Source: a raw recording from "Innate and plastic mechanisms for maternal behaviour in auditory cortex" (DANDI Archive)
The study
Pups away from the nest emit ultrasonic distress calls, and virgin females co-housed with a mother and litter can come to retrieve them. The authors imaged calcium in excitatory or inhibitory auditory cortex neurons of female mice during tones, recorded pup calls and tempo-morphed calls, asking how far call sensitivity is innate or shaped by experience and oxytocin.

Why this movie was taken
It is one of many recordings of NV47 across co-housing, with retrieval tested every 12 h; this session is 24 h before her first retrieval. Pup calls with changed inter-syllable intervals were played; the file name suggests a set made from prototypical call 71b, but sound times are not stored. One grey panel shows two-photon imaging in vivo of a calcium indicator (not named) in inhibitory neurons; cells brighten as calcium rises with firing. Listed strain C57BL/6. Frames are about 0.26 s apart (3.9 Hz); the clip is 58.62 s from the middle of a longer recording (raw frames 1033-1266 of 2020). A running mean over 5 frames (1.3 s) and spatial smoothing blur fast events; fine flicker is photon noise. Motion and bleaching are uncorrected; contrast is fixed; scale and orientation are unknown. The excerpt was not chosen for its content and may be uneventful.

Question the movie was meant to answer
Do inhibitory neurons change brightness while morphed pup calls are played, and if so which cells, when and for how long?

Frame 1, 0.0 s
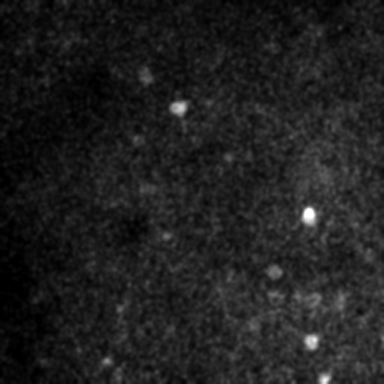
The labelled cells are inhibitory neurons of the auditory cortex, GABA-releasing interneurons that are sparse among the excitatory cells, which carry no indicator here and stay dark. When an interneuron fires, calcium enters through voltage-gated channels and the indicator brightens, then dims over roughly a second or so as calcium is pumped out. In auditory cortex generally, such cells are driven by thalamic and local excitatory input, and their GABA sharpens the timing and selectivity of responses to sound. The experiment asks whether they follow pup calls when the gaps between syllables are altered, in a virgin female still 24 h from her first retrieval.

At this moment a handful of somata stand out from dim neuropil, one far brighter than the rest. A single frame cannot separate recent firing from high indicator expression, so brightness alone does not yet mean activity. Several fainter cells near the dimmer round soma form rings, as expected when the indicator stays in the cytoplasm and out of the nucleus. The brightest cells look filled, which could reflect high calcium, heavy expression with indicator in the nucleus, or the optical plane grazing the soma. Dark patches are probably blood vessels or unlabelled tissue. Only changes from this baseline will reveal responses.

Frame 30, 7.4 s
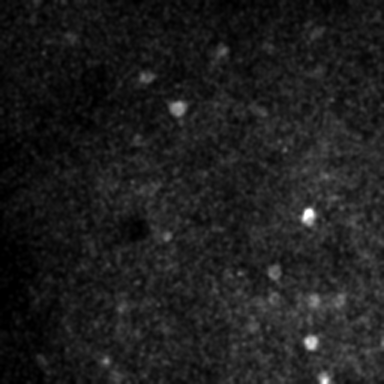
Two faint inhibitory neurons change calcium at different times while the brightest soma also fluctuates. A faint cell between the brightest soma and the nearby edge of the field peaks at about 1.5 s, is weaker at 2.6 s and is almost lost in the neuropil by 3.6 s. This rise and decay fits a short burst of spikes followed by calcium clearance, with the averaging stretching its apparent length. The brightest soma and the faint cell beyond the second-brightest one peak near 1 s too, and the neuropil is mildly raised until about 2.6 s, so a shared drive or a small movement of the tissue cannot be excluded. The edge cell, however, roughly doubles, far more than they do.

Another faint cell, beyond the bright soma in the opposite part of the field, emerges by 4.9 s and is still rising at 7.4 s. Its calcium has probably stayed raised through repeated firing, though its signal is weak. The compact bright neuron nearest the edge also gains slowly from about 5 s.

Without sound times, none of these changes can be assigned to a call.

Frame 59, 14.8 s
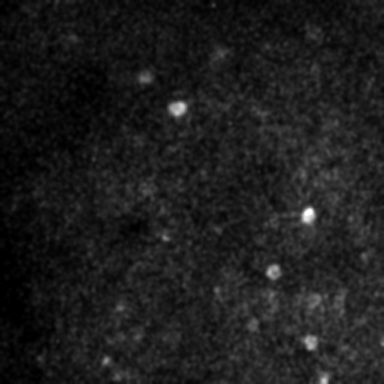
The fine processes of the labelled inhibitory neurons brighten together for about a second near 12 s, the first clear field-wide rise. The neuropil gains about a fifth in displayed brightness and returns by 13 s, most strongly where the labelling is densest around the brightest soma. Because neuropil pools many dendrites and axons, this probably reflects many interneurons active at once. The compact neuron and the faint cell beyond the second-brightest soma rise with it.

Single cells otherwise follow their own courses. The brightest soma swells at about 8.5 s, before this rise, and is back near its earlier level by 10.0 s, which fits a brief burst on top of a high resting signal, though display saturation hides part of its range. The round soma near it brightens between 10 and 11.5 s, falls back by 13 s and brightens again at about 14 s, so it fires, or is sampled, intermittently. The compact neuron dims between 7.4 and 10.0 s and its ring shape becomes visible, as expected if cytoplasmic calcium falls after activity. A slow focus shift could contribute to the opposite changes, but explains a brief neuropil rise less well. No change can be tied to a call.

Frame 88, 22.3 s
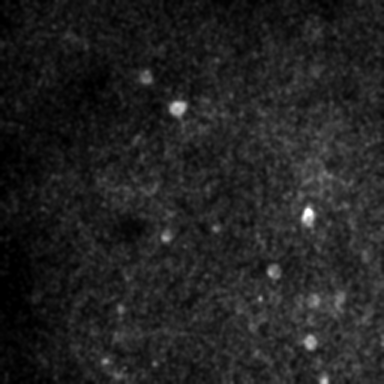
An inhibitory neuron beside the small dark, vessel-like patch in mid-field probably starts a burst of firing at the end of this interval, together with a brief rise across the neuropil. The cell is faint at 20 s, begins to gain from about 21.5 s and stands out as a compact soma at 22.3 s. A small soma farther from the patch appears at the same time, the brightest and second-brightest somata recover, and the neuropil gains about a fifth over its baseline. These neurons probably share an input. A slight focus shift could help reveal the small spots, but would less easily brighten processes across the whole field. This neuropil rise comes about 10 s after the one near 12 s, a spacing worth watching, since regularly delivered sounds could produce it.

Before this, the brightest soma peaks near 18.4 s and falls to a low point at about 20 s, consistent with another short burst. Several other somata are also dim at 20 s, so a small shift or a shared lull may deepen that trough. The round soma dims by about 17–18 s and stays lower, as if its raised firing had eased. Without sound times, no change can be assigned to a call.

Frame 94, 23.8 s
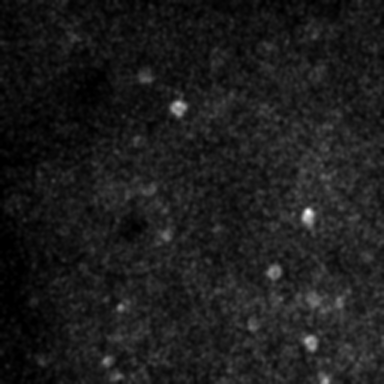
The brief shared rise among these inhibitory neurons ends. The neuropil falls back to its baseline by about 23.5 s, so its surge lasted little more than a second, much of it set by the averaging. The neuron beside the vessel-like patch fades from about 22.8 s but stays above its faint level of 20 s, a partial decline that fits calcium clearance after a short burst or some continued firing. The two small spots that appeared with it are lost or nearly lost by 23.8 s, and the second-brightest soma and the bright soma farther toward the field edge keep pace only weakly.

Somata, spots and neuropil rising and falling together favour a shared input. A shift in imaging depth remains possible for the small spots, and may explain why a faint soma near the round neuron becomes clearer as the others fade. The brightest soma dims slightly and becomes elongated, so its own burst, if any, was modest. No response to a call can be identified.

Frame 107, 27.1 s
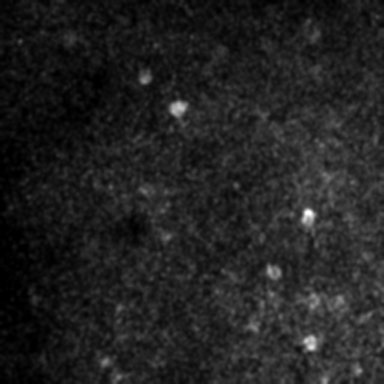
The neuropil of these inhibitory neurons rises again at the end of this interval, climbing from about 26 s to a peak near 27.1 s at roughly a fifth above baseline. The compact neuron near the field edge rises with it, and so do the second-brightest soma and the faint cell beyond it. This is about 5 s after the previous rise, half the spacing between the earlier ones, so probably many processes and a few somata are being driven together again. Where labelling is dense the gain is largest.

The faint cell between the brightest soma and the nearby field edge becomes clearer at about 24.8 s and stays compact through 26.1 s, a weak gain that could be brief firing. Its loss of contrast by 27.1 s owes much to the brightening neuropil around it. Meanwhile the cell beside the vessel-like patch fades only slowly. The round soma becomes a clear ring, so the plane may now cut through its indicator-poor nucleus, and slight drift in depth may add to these small changes. The brightest soma changes little, and no call response can be identified.

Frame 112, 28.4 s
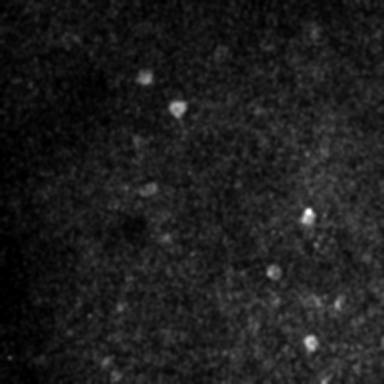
The shared rise in the neuropil of these inhibitory neurons ends within about a second, fading from 27.1 s to near baseline by 28.4 s. Calcium in the fine processes has probably been cleared as their common drive stopped. The compact neuron outlasts it, peaking near 27.4 s, staying raised until about 28.2 s and only then dimming, as a soma would after a short burst. The faint cell beyond the second-brightest soma also keeps its gain to the end of the interval, so not every cell follows the neuropil down.

Some shape changes probably come from a slight shift of the imaging plane. Between the second-brightest soma and the vessel-like patch, an elongated cell sharpens from a diffuse smudge into a faint ring at about 27.6 s, while the second-brightest soma gains a darker centre, probably its nucleus, and tapers toward what is probably a dendrite. The round soma does the reverse, its ring becoming more evenly filled. Of two neighbouring faint cells beyond the round soma, one keeps its signal as the other fades. The brightest soma stays high, and no call response can be assigned.

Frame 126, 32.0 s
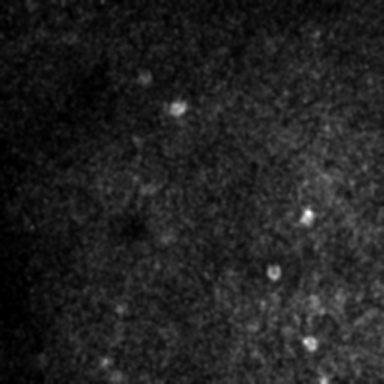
The faint inhibitory neuron beyond the second-brightest soma loses the signal it had gained since about 26 s. It dims through 28.9 s, is weak by 30.2 s and does not recover, a decline that fits calcium clearance after firing stops. However, the elongated cell near the vessel-like patch blurs back into a smudge and the second-brightest soma loses its tapered outline, so a returning shift in depth probably contributes.

The brightest soma is strongest and most filled around 29.7–30.2 s, then shrinks and dims by 32.0 s, consistent with another modest burst. The round soma near it follows a different course, becoming a brighter, sharper ring by 31.5–32.0 s. More cytoplasmic calcium or a plane better centred on its nucleus could explain this. Surrounding neuropil brightens at about the same time, perhaps from activity in many fine processes, but a focus change could do the same. Whether this spreads or persists will matter; no call response can be assigned.

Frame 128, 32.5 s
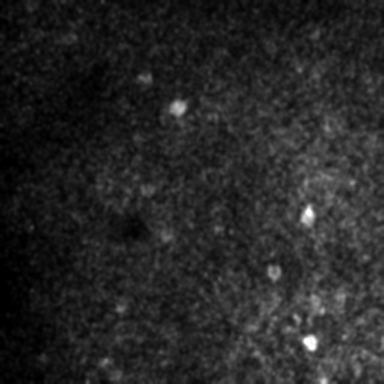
The compact inhibitory neuron on the far side of the round, ring-shaped cell from the elongated soma begins a strong rise in calcium, and the neuropil across the field surges with it. The cell's darker centre fills in and its whole body gains about half again in brightness from 32.0 to 32.5 s, as expected if spikes admit calcium faster than it is cleared. The running mean would turn a sharp onset into such a ramp, so the true rise may be quicker.

Over the same half second the neuropil climbs well above its earlier peaks, most strongly in the densely labelled tissue around this neuron and the brightest soma. Many interneuron processes are therefore probably active together, about 10 s after the rise near 22 s. The brightest and second-brightest somata gain more modestly, and the ring-shaped neuron hardly changes despite the brighter surroundings, which argues against a general change in light or focus. The elongated soma's tapered tip, probably the base of a dendrite, may reflect a small shift in plane. The regular spacing makes a sound-driven surge plausible, but without sound times no call can be assigned.

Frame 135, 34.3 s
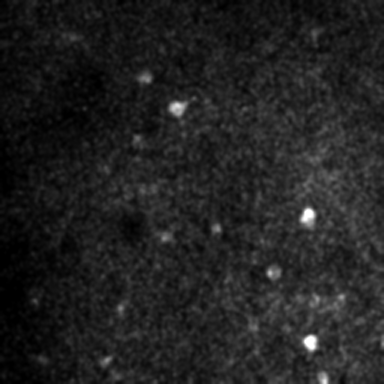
The surge among these inhibitory neurons reaches its crest. The neuropil peaks at about 33.3 s, nearly half above its baseline in the display and the strongest rise so far, then falls steeply by 34.3 s. The compact neuron peaks with it, nearly saturating the display, and loses only a little by 34.3 s, as expected if a soma that has fired strongly clears its calcium more slowly. A small soma beyond the cell beside the vessel-like patch roughly doubles, peaking at about 33.5 s, and the vessel-side cell rises too. Both also brightened with the neuropil near 22.3 s, so this set of cells probably shares an input.

Sharp, fine processes stand out around the compact neuron at the crest, which supports real activity in dendrites and axons rather than blur from focus. The crest follows the rise near 22.3 s by about 11 s, close to the earlier interval of about 10 s. Some somata change outline meanwhile, the ring-shaped neuron filling in and the elongated soma losing its tapered tip, so a small shift in depth may accompany the surge. Movement or arousal could recur with such timing as well as sound, so no call response can be assigned.

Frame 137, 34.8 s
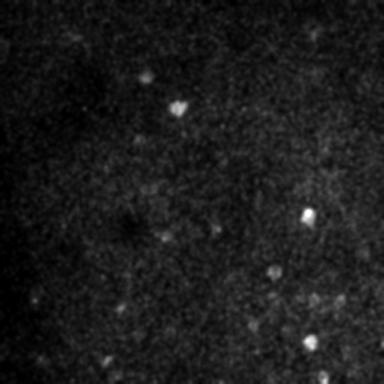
The surge among these inhibitory neurons dies away. The neuropil is back to baseline by 34.8 s, while the compact neuron, already past its peak, dims clearly between 34.3 and 34.8 s and keeps much of its gain. A soma that lags its surroundings in this way fits calcium clearance after a strong burst, which supports the firing suspected since 32.5 s.

The decline is shared. The small soma beyond the cell beside the vessel-like patch loses part of its signal and the vessel-side cell fades too, each at its own pace, as the cells that rose together now recover together. The second-brightest soma loses the fine point I took for a dendrite base and broadens into a notched outline, while the elongated soma tapers again. Such shape changes suggest that the plane is still moving slightly, but a common end to activity accounts better for the field-wide fall. No cell shows a convincing new rise, and no call response can be assigned.

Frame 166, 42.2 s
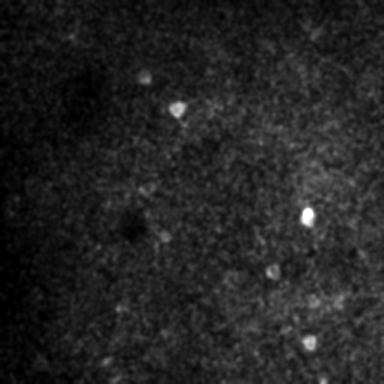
The faint inhibitory neuron between the brightest soma and the nearby field edge probably fires another burst. It strengthens by 38.4 s, is a compact bright soma at 39.2–39.7 s and is almost gone by 41.0 s, echoing its rises near 1.5 and, weakly, 24.8 s. Intermittent firing on a low resting signal would explain this, with calcium cleared between bursts.

The brightest soma and the faint cell beyond the second-brightest one wax and wane roughly together: weak at 37.4 s, stronger at 39.7 s, weaker at 41.0 s and up again at 42.2 s. Shared drive is possible, but so is depth wobble. Yet the edge cell stays weak at 42.2 s, when both are strong, so a simple wobble explains its burst less well.

The compact neuron drops by 36.1 s to a dimmer ring, strengthening the case that its raised firing ended, and stays there until 41.7 s. It then brightens again as the neuropil climbs across the field at 42.2 s, the same pairing as in the surge near 33 s. Activity is therefore the better reading of this new rise, though neither change can be tied to a call.

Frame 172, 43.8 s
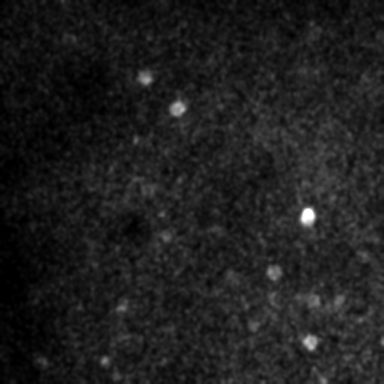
The neuropil surge among these inhibitory neurons peaks at about 42.8 s, more than a third above baseline, and is nearly gone by 43.8 s. The compact neuron rises and falls with it, brightening to a peak at 42.8 s and dimming by 43.8 s, as it did in the surge near 33 s. Neuropil pools many fine dendrites and axons, and the same densely labelled tissue is strongest in both surges, so many interneurons are probably driven together again. The rises near 12, 22, 33 and 43 s come at intervals of 9.5 to 11 s, with one between at 27 s. Sounds delivered on a regular schedule could produce this, but so could recurring movement or arousal.

The faint cell beyond the second-brightest soma keeps gaining as the neuropil fades, probably through its own continued firing. Some somata also change outline: the second-brightest loses its downward point, probably a dendrite base, and the round soma fills in, so the plane may have shifted a little. The round soma's brightness barely changes at the surge, however, which argues against focus as its cause. The brightest soma stays saturated, hiding small calcium changes. No call response can be assigned without sound times.

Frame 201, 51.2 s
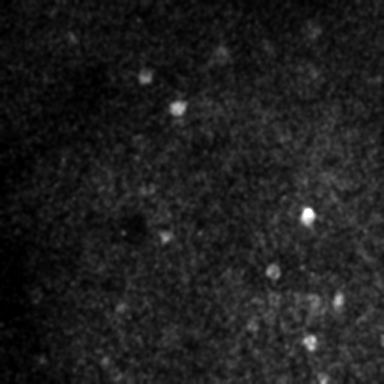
A faint inhibitory neuron between the brightest soma and the compact neuron, on the side toward the nearby field edge, fires what is probably the clearest burst so far. It rises modestly at 45.1 s, falls back by 46.3 s and strengthens a little at 48.6 s. By 49.9 s it is a compact, nearly saturated soma, and by 51.2 s it has lost most of that gain but stays above its start. This fast rise and slower fall fits spike-driven calcium entry followed by clearance. Its immediate neighbour stays faint and the compact neuron gains only modestly, so a depth shift alone explains it poorly.

A few cells move with it. The faint edge cell rises near 45.5 and again near 49.5 s, the cell beside the vessel-like patch brightens at 49.9 s and remains raised at 51.2 s, and the brightest soma is high at both times. The cell beyond the second-brightest soma reaches its strongest level at about 45.3 s. A shared input to this small group is plausible, since no other somata dim as a clear counterpart, though slight movement could add to the weaker gains. Neuropil shows only a slight rise near 49.7 s, so this burst is not part of the broad surges. It could be sound-driven or spontaneous.

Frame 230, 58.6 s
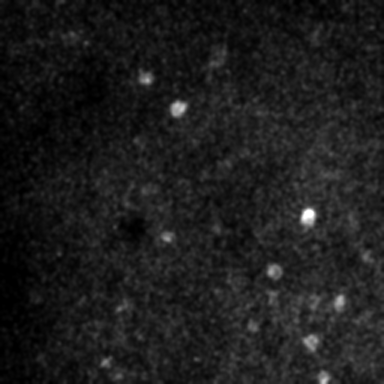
The inhibitory neuron that burst near 49.9 s clears its calcium, then probably bursts again. It is a weak smudge by 53.8 s and stays so through 56.1 s. By 57.3 s it is a nearly saturated soma, and by 58.6 s it has lost about half its gain. The same partners move with it: the brightest soma and the cell beside the vessel-like patch dim from 52.5 to 56.1 s and recover at 57.3 s, as does the faint edge cell, which also rose near 49.5 s. Repetition of this grouping supports a shared input, although a recurring depth shift could pick out some of the same cells. Against depth alone, the burst cell fades by 58.6 s while the vessel-side cell stays high and the round neuron changes little.

The neuropil follows a different beat. It rises by about a sixth near 53.2 s, when the burst group is dim and the compact neuron slightly raised, and again near 57.6 s. Its stronger rises near 12, 22, 33, 43 and 53 s are about 10 s apart, with weaker ones between, close to a 5 s rhythm. Such regularity makes sound-timed activity a serious possibility, but the sound times needed to call either pattern a pup-call response are missing.

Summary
The indicator reports calcium in sparse auditory cortex interneurons, whose GABA normally shapes the timing and selectivity of excitatory responses. Firing admits calcium and brightens a cell, and clearance dims it over seconds. Two patterns stand out. First, the neuropil, which pools many interneuron processes, rose across the field in brief pulses. The main ones peaked near 12, 22, 33, 43 and 53 s, about 10 s apart, with others between, as at 27 s. The largest, at 33.3 s, raised displayed neuropil brightness by nearly half; the compact neuron surged with it and again at 42.8 s, while the round soma barely changed. Second, single cells burst at other times: the faint edge cell near 1.5, 39.5, 45.5, 49.5 and 57.3 s, the brightest soma near 8.5 and 18.4 s, and most clearly a previously faint cell at 49.9 and 57.5 s, with gains in the brightest soma and vessel-side cell. Sideways drift stayed within about a pixel. Ring-shaped somata sometimes filled in and reopened, so small depth shifts probably add to the weaker changes.

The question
The movie answers this partly. Some inhibitory neurons do change brightness, for about one to a few seconds. The strongest single cells are the late-bursting cell between the brightest soma and the compact neuron (49.9 and 57.5 s), the compact neuron (32.3–34.8 s and 42.8 s) and the edge cell (39.5 s). The neuropil pulses are the best candidate for a sound response, because they keep a period of about 5.1 s more regularly than chance timing would give. Another female's tone recording from this dataset shows the same period at nearly the same place in its frame count. The rhythm was weak or absent in the four other morphed-call recordings, including one of this mouse at the same stage, so it is not a reliable signature of calls. Whether morphed pup calls caused any change remains unproven without sound times. Saturation hides changes in the brightest soma, and this session alone cannot show effects of experience.

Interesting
1. The neuropil pulses may be sound-timed population activity. In striatum, neuropil of labelled cholinergic interneurons reads out their collective spiking (PMC6338468), and the same could hold here. The compact neuron rises with the pulses. Confidence is moderate that they are real shared activity, and low to moderate that sound drives them. Tones can also trigger whisking in mice (PMC13326863), so movement is a rival cause. Sound times with whisker and pupil video would separate these.

2. The late-bursting cell fired twice about 7.5 s apart, with the same partners brightening, and did not follow the neuropil rhythm. A shared sensory or arousal-related input is one guess. Confidence is low to moderate, since near 1 s the brightest soma was just as bright without it, and depth shifts could contribute. A longer registered recording would test it.

3. The interneurons differ in activity: the edge and late-bursting cells fire intermittently from a low baseline, the compact neuron follows the neuropil pulses, and the round soma does not. Different interneuron classes are one guess, with low confidence. Matching imaged cells to parvalbumin, somatostatin and VIP staining would test it.

